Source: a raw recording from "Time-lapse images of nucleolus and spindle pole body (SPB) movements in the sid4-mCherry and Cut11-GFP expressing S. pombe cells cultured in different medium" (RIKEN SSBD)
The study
Living Schizosaccharomyces pombe grown in five media (YEA with 3% glucose, taken as the reference; YEA with 0.04% glucose; YEA with 3% glucose and NH4Cl; EMM; EMMG) were filmed to study how nutrients affect movements in the nucleus. Each medium was imaged on a single day.

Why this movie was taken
It is one of several fields in EMMG, a minimal medium with glutamate as nitrogen source, and was not chosen for any event. Green is Cut11-GFP (nuclear envelope). Magenta, taken about 5 s after green, is uncertain: the archive lists Sid4-mCherry (spindle pole body) but names the dataset 'nucleolus'; the labelled body is about 1 µm wide, so probably nucleolar. Overlap is white. Spinning-disk confocal; each frame is a maximum projection of 41 planes 0.2 µm apart, lightly smoothed, so depth is lost and envelopes can look like mottled discs. 61 frames, 30 s apart, 0 to 30 min; 0.16 µm per pixel. Thirteen wholly black frames are missing files. Contrast is fixed; no bleaching or drift correction. No stimulus is recorded; temperature and time in medium are unknown.

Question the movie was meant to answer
How do the nuclear envelope and the red-marked body move and change shape over 30 min in cells grown in EMMG?

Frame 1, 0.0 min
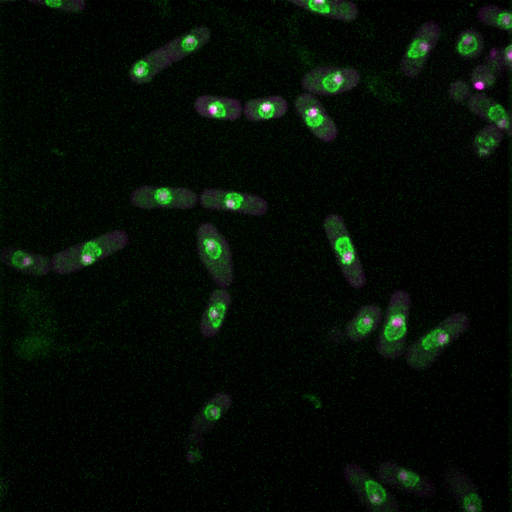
These fission yeast cells are almost all in interphase, each holding one nucleus near the middle of the rod. Cut11 is a membrane-spanning nucleoporin, so Cut11-GFP outlines the envelope through its pores; in other work it also gathers at the spindle pole bodies in mitosis. *S. pombe* divides by closed mitosis, with the envelope intact around the spindle. In interphase, microtubule bundles attached to the envelope push against the cell tips, centring the nucleus and deforming it, while chromatin and the nucleolus load it from inside. The movie asks how much the envelope and the marked body move and change shape during growth on glutamate.

Several nuclei are oval or pear-shaped rather than round, and in the central cell of the close-up the body fills a narrower lobe at one end. A broad body set within the outline suits a nucleolus better than a spindle pole body, which should be a small dot on the envelope, though projection hides depth. One upper-left rod holds two small, well-separated nuclei, each with its own body, so it has probably finished nuclear division but not separation. End-to-end pairs are probably recent sisters. No stretched, dividing nucleus is evident. A few cells in the upper-right cluster lack a clear envelope and look unhealthy.

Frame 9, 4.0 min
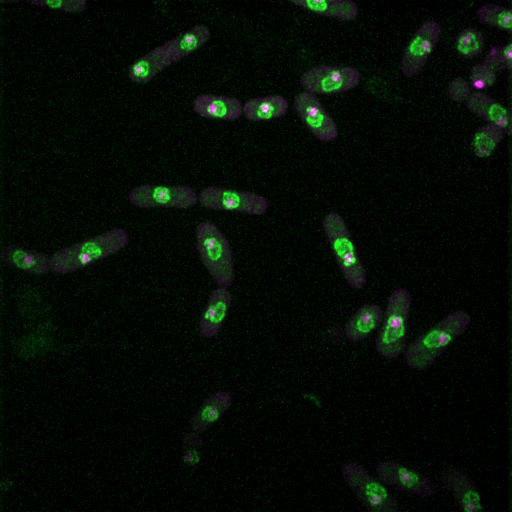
These interphase nuclei are being deformed continually, but none travels far along its cell. Cut11-GFP outlines shift between rounder, oval and angular within 30 s to a minute and partly reverse, as expected of forces that come and go rather than of growth. Microtubule bundles pushing in turn from opposite cell tips probably cause much of this, with chromatin pulling from inside, though neither is labelled and rotation of an uneven nucleus in projection would look similar.

The marked body mostly keeps its side of the nucleus. In the long central cell it stays in the end lobe while the neck behind it narrows and widens, looking sharply pinched at 4 min. A persistent polar position fits a nucleolus tethered to chromatin and envelope, but the 5 s channel delay blurs small offsets.

The two nuclei of the upper-left rod stay more than 9 µm apart, supporting completed division. The lowest cell of the upper-right cluster, patchy at first, now shows a fairly clear rounded envelope, unlike its neighbours that lack one.

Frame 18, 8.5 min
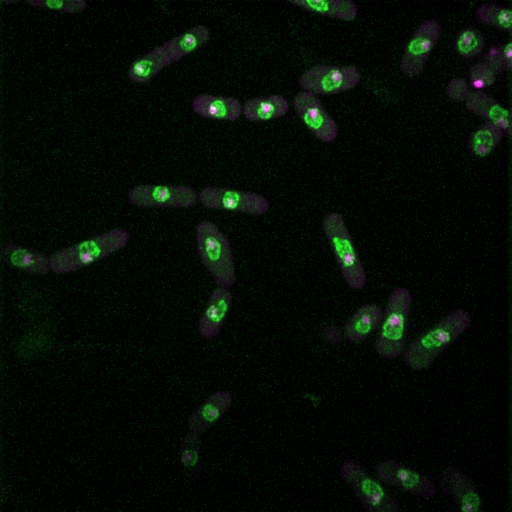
The nuclei keep changing shape around a nearly fixed position, and the sharpest deformation so far proves reversible. In the long central cell, the neck behind the marked body has largely filled out by 5 to 5.5 min, yet by 8.5 min the envelope is angular again, tapering towards the body, with a small corner at the opposite end. The envelope therefore yields and recovers within about a minute. Short-lived pushes from microtubules, or pulling by attached chromatin, are likely causes, though neither is labelled; in other work on *S. pombe*, removing microtubules shrinks such fluctuations (PMC4490570). A second nucleus folds too: in the small cell just below the tapered one, a cleft opens beside the body by 6.5 to 8.5 min.

The body stays at the same pole of the long central nucleus, and in most neighbours it also keeps its side. Such constancy while the outline changes argues against free tumbling of the whole nucleus and supports an anchored nucleolus. The cells themselves stay put to within about 0.2 µm, so these are changes of nuclei inside still cells.

The two nuclei of the upper-left rod hold their distance, and no nucleus stretches into a dividing form.

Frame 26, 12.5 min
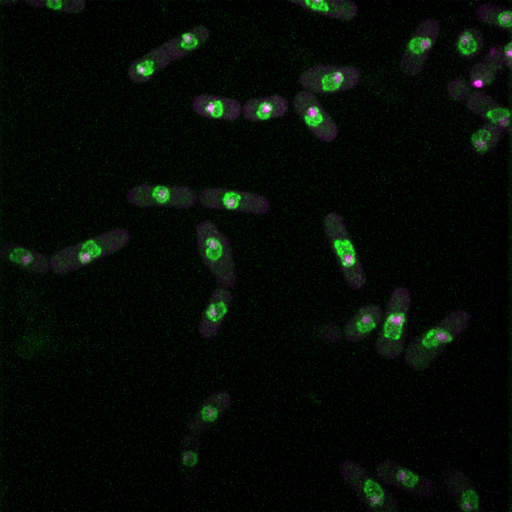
One cell is probably entering mitosis while the other nuclei flex in place. In the right cell of the lower three-cell group, Cut11-GFP gathers into a bright cluster on one side of the envelope by 10.5 to 11 min and stays there to 12.5 min. In other work Cut11 is recruited to the spindle pole bodies from prophase to mid anaphase (PMC5981266), so this cluster probably marks newly inserted poles still close together.

The upper-left rod is also dividing: from about 9 to 11 min its cytoplasmic signal drops in a thin line midway between its nuclei, as a septum would exclude it.

The marked body is anchored loosely rather than rigidly. In the left cell of the short end-to-end pair, it bulges toward the outer cell tip at 9 min, sits obliquely at 11 min, then returns by 12 to 12.5 min. There and in the oblique neighbour, the Cut11-GFP rim over the body is only about half as bright as on the flanks. Other work finds fewer pores over the *S. pombe* nucleolus (PMC8967992), so the envelope probably continues there with sparse pores.

The long central nucleus goes from broad and blocky at 11 min to tapered at 12 min, while the left nucleus of the longer horizontal pair stays nearly round, so deforming load differs between cells.

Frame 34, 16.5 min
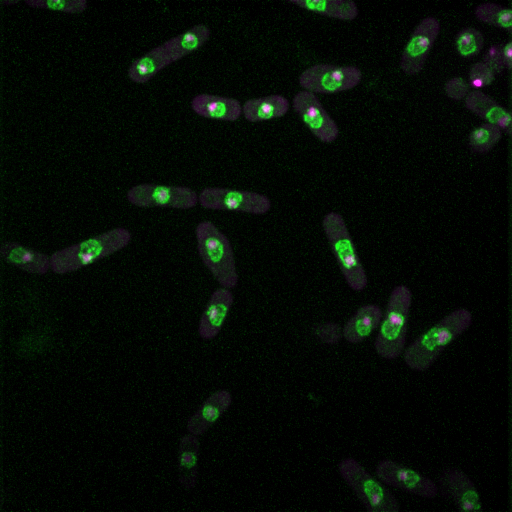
Two cells now prepare to divide. In the right cell of the lower three-cell group, the bright Cut11-GFP cluster resolves into two spots, about 0.9 µm apart at 13.5 min and 1.4 to 1.5 µm by 15 to 16.5 min. Two separating poles on an unstretched nucleus fit a short, growing spindle, although tubulin is not labelled. In the right member of the left end-to-end pair, a similar bright spot appears by 14.5 to 15.5 min, so it probably enters mitosis a few minutes later.

In interphase nuclei the envelope often folds at the border between the marked body and the rest of the nucleus, and these folds relax. In the tapered cell below the longer horizontal pair, Cut11-GFP shows a waist just behind the body at 12.5 to 13 min, gone by 14.5 min; the nucleus is then drawn to a point at 15.5 min and egg-shaped by 16.5 min. The long central nucleus is flared and notched at 13 min and a smooth teardrop at 14.5 min. Nucleolus and chromatin probably differ in stiffness, so load bends the envelope at their junction.

The body keeps its pole in both. In the lowest upper-right cell, it swings from the outer end to the opposite side between 12.5 and 16.5 min, while the nuclear outline shrinks and the cell outline shifts; the whole cell probably tilts or rolls.

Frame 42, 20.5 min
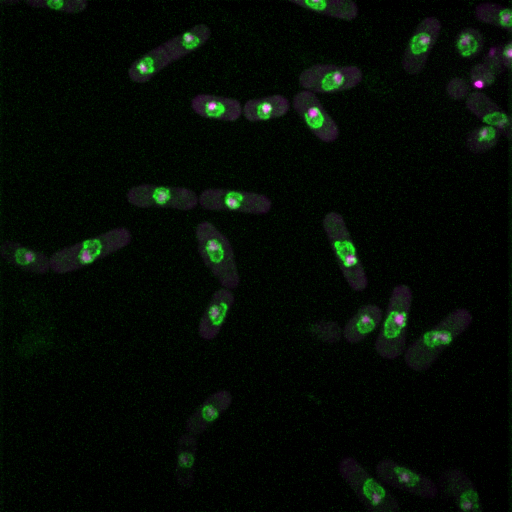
The first mitotic cell starts anaphase as this interval ends, while the second assembles its spindle. In the right cell of the lower three-cell group, the two Cut11-GFP spots are about 1.8 µm apart at 17 to 18 min. By 20.5 min they have dimmed, the nucleus is oblong and the marked body is drawn out along it. In other work Cut11 stays at the poles until mid anaphase (PMC5981266), so early anaphase is the best reading. In the right member of the left end-to-end pair, two bright spots move apart from about 1.5 µm at 18 min to 2.3 µm at 20.5 min and sit on opposite sides of a nucleus that has not elongated, as expected of a short spindle before anaphase.

Interphase nuclei keep yielding and recovering. The small cell just below the tapered one is a compact oval at 17 min, is cleft beside the marked body at 18 to 19 min as it was at 6.5 to 8.5 min, and largely fills out by 20.5 min. A cleft returning at one place supports a weak nucleolus–chromatin junction.

The long central nucleus is drawn to a point opposite the body at 18 min. In other work the interphase spindle pole body lies far from the nucleolus (PMC6829894) and anchors microtubules, so a bundle could be loading that site, though no marker here shows it.

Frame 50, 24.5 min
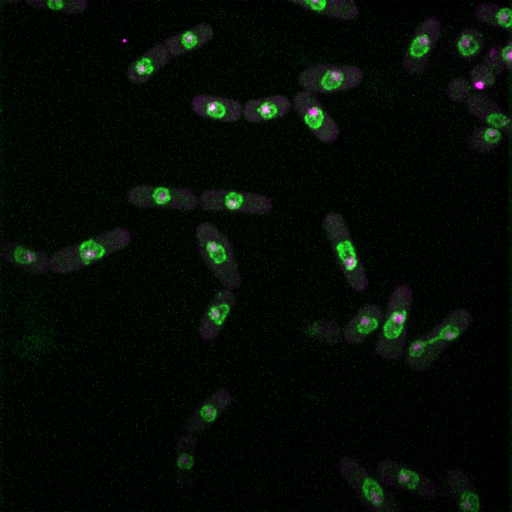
The right cell of the lower three-cell group goes through anaphase, driven probably by an elongating spindle (not labelled). Its nucleus lengthens at 21 min, narrows at the waist by 22 to 22.5 min, and becomes a dumbbell by 23 min. At 24.5 min two rounded daughters are joined by a thin Cut11-GFP bridge. Unlike the reversible interphase folds, this change runs one way, and the continuous bridge is what closed mitosis predicts. The marked body stretches along the axis at 21 min and is two masses by 21.5 min, which part at about 1.1 µm per minute from 22 to 24.5 min. A broad body within each daughter, rather than a dot at its outer pole, supports a nucleolus that is partitioned.

The right member of the left end-to-end pair is still before anaphase, with two Cut11-GFP spots 2.3 to 2.9 µm apart on opposite sides of a compact nucleus, as expected of spindle poles.

The upper-left rod begins to separate. The thin dark line between its nuclei, visible since about 9 to 11 min, turns abruptly into a cleft at 24 min and the two halves bend apart, as expected when a completed septum is cleaved. Elsewhere, interphase nuclei keep flexing around their usual positions.

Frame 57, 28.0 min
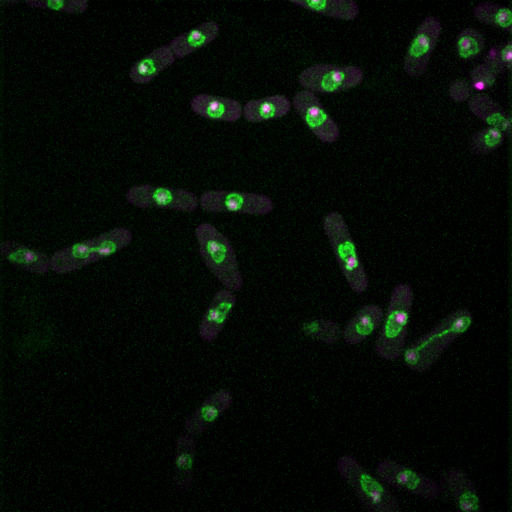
A second cell, the right member of the left end-to-end pair, now goes through anaphase at nearly the same pace as the first. Its two Cut11-GFP pole spots have faded by 25 to 25.5 min as the compact nucleus elongates. The nucleus is waisted at 26 min, and by 28 min is two rounded lobes joined by a short, thin neck. Loss of the spots as the nucleus lengthens again fits Cut11 leaving the poles in anaphase. The marked body stretches along the division axis at 25 to 25.5 min, then splits between the lobes. A stretched, split body fits a nucleolus and not a spindle pole body. In the right lobe it lies toward the neck, as expected if rDNA trails in segregation, though no chromatin marker shows it.

The first dividing cell is probably in late anaphase B: its daughters have moved from about 5.4 to 9.3 µm apart since 24.5 min, near the cell tips, and a continuous Cut11-GFP bridge still joins them. The unlabelled spindle probably lengthens inside it.

The upper-left sister cells part a little further. Interphase nuclei still flex in place, and the small cell below the tapered one is cleft again.

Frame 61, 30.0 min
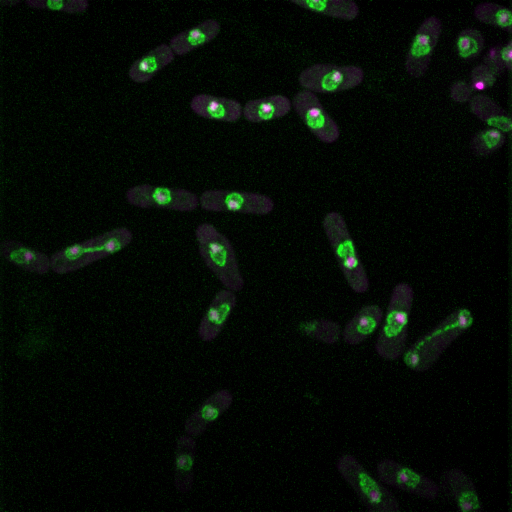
The two dividing cells are now at different stages of the same elongation. In the left one, the daughter nuclei move from about 3.8 to 5.8 µm apart in 2 min and the short neck draws out into a thin Cut11-GFP bridge, as expected of mid anaphase B. In the right one, separation grows only from 9.3 to 9.8 µm and the daughters sit at the cell tips. Its bridge bows further, from about 0.5 µm off the straight line at 28 to 28.5 min to 1.2 µm at 30 min, and becomes more beaded, but remains traceable end to end. A spindle still pushing against nuclei stopped at the tips would bend this way, and the beading probably reflects patchy pores, since Cut11 remains in midzone pores in other work (PMC8967992); neither a clear break nor a septum is evident. Each daughter keeps a marked body, again supporting nucleolar partition.

Interphase nuclei still flex in place: the long central one tapers at 29.5 min, then is notched again beside its body at 30 min, while those of the longer horizontal pair stay nearly round. Over 30 min on glutamate, then, interphase shape change is reversible. The body keeps its side in most nuclei, but in the left cell of the short pair it has swung by about 60° from the pole to the flank. Only mitosis moves nuclei far.

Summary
In these fission yeast cells the nucleus is held near mid-cell while unlabelled forces, probably microtubule pushing and chromatin pulling, repeatedly deform its envelope. Cut11-GFP outlines shift between round, tapered and notched within 30 s to a minute, then recover. The long central nucleus was pinched at 4 min, smooth at 14.5 min and notched again at 30 min.

Mitosis replaces this flexing with one-way elongation inside a continuous envelope, and Cut11 announces it. In the right cell of the lower three-cell group, Cut11 gathered at one site from about 11 min, formed two separating spots by 13.5 min, probably the spindle poles, and faded from them as the nucleus lengthened at 20.5 to 21 min. It was a dumbbell by 23 min and reached its tips by about 29 min, with the bridge still traceable. The right cell of the left end-to-end pair followed, with spots from about 14.5 min, anaphase from 25 min and a thin bridge by 30 min. The marked body stretched and was divided between daughters, as expected of a nucleolus. The upper-left rod, with nuclei already divided at 0 min, showed a septum-like line from about 9 to 11 min and split at 24 min.

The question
The movie answers partly. Interphase envelopes deform reversibly without net migration (4, 8.5, 14.5, 20.5 and 30 min), whereas anaphase nuclei lengthen and separate at about 1 µm per minute (22 to 30 min). The body usually keeps its side; in anaphase it stretches and splits (21 to 22 and 25 to 28 min).

There are exceptions. In the left cell of the short pair the body swings about 60° from pole to flank over 30 min, and in the oblique rod of the upper-right cluster it shifts from the flank toward one end by 24.5 min. In the lowest upper-right cell it changes side between 12.5 and 16.5 min as the nuclear outline shrinks, so that cell probably tilts or rolls; nuclear rotation could explain the others. Projection, the 5 s channel delay and uncertain marker identity limit shape and offset measurements. One EMMG field cannot show a nutrient effect.

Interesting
1. Envelope folds recur beside the marked body (4, 6.5 to 8.5, 13, 18 to 19, 30 min). The nucleolus–chromatin junction may be mechanically weak. The folds are clear, but the cause is uncertain. Image a confirmed nucleolar marker, chromatin and tubulin in 3D, then depolymerise microtubules.

2. Cut11-GFP is faint over the body's outer edge in some nuclei, about half the flank brightness in the oblique cell throughout. Pores may be sparse over the nucleolus, as other work reports (PMC8967992), perhaps softening or tethering that region differently. I am moderately confident, since the loss is slight in other nuclei and projection may mislead. Compare a second nucleoporin with a general membrane marker in single planes.

3. The right dividing cell's bridge bows to about 1.2 µm once its daughters reach the tips (30 min). Its spindle may keep elongating against that limit and buckle, though a slack bridge after spindle disassembly is possible. Confidence is low, with one cell at the movie's end. Film labelled tubulin for longer, and cut the spindle with a laser to see whether the bow relaxes.

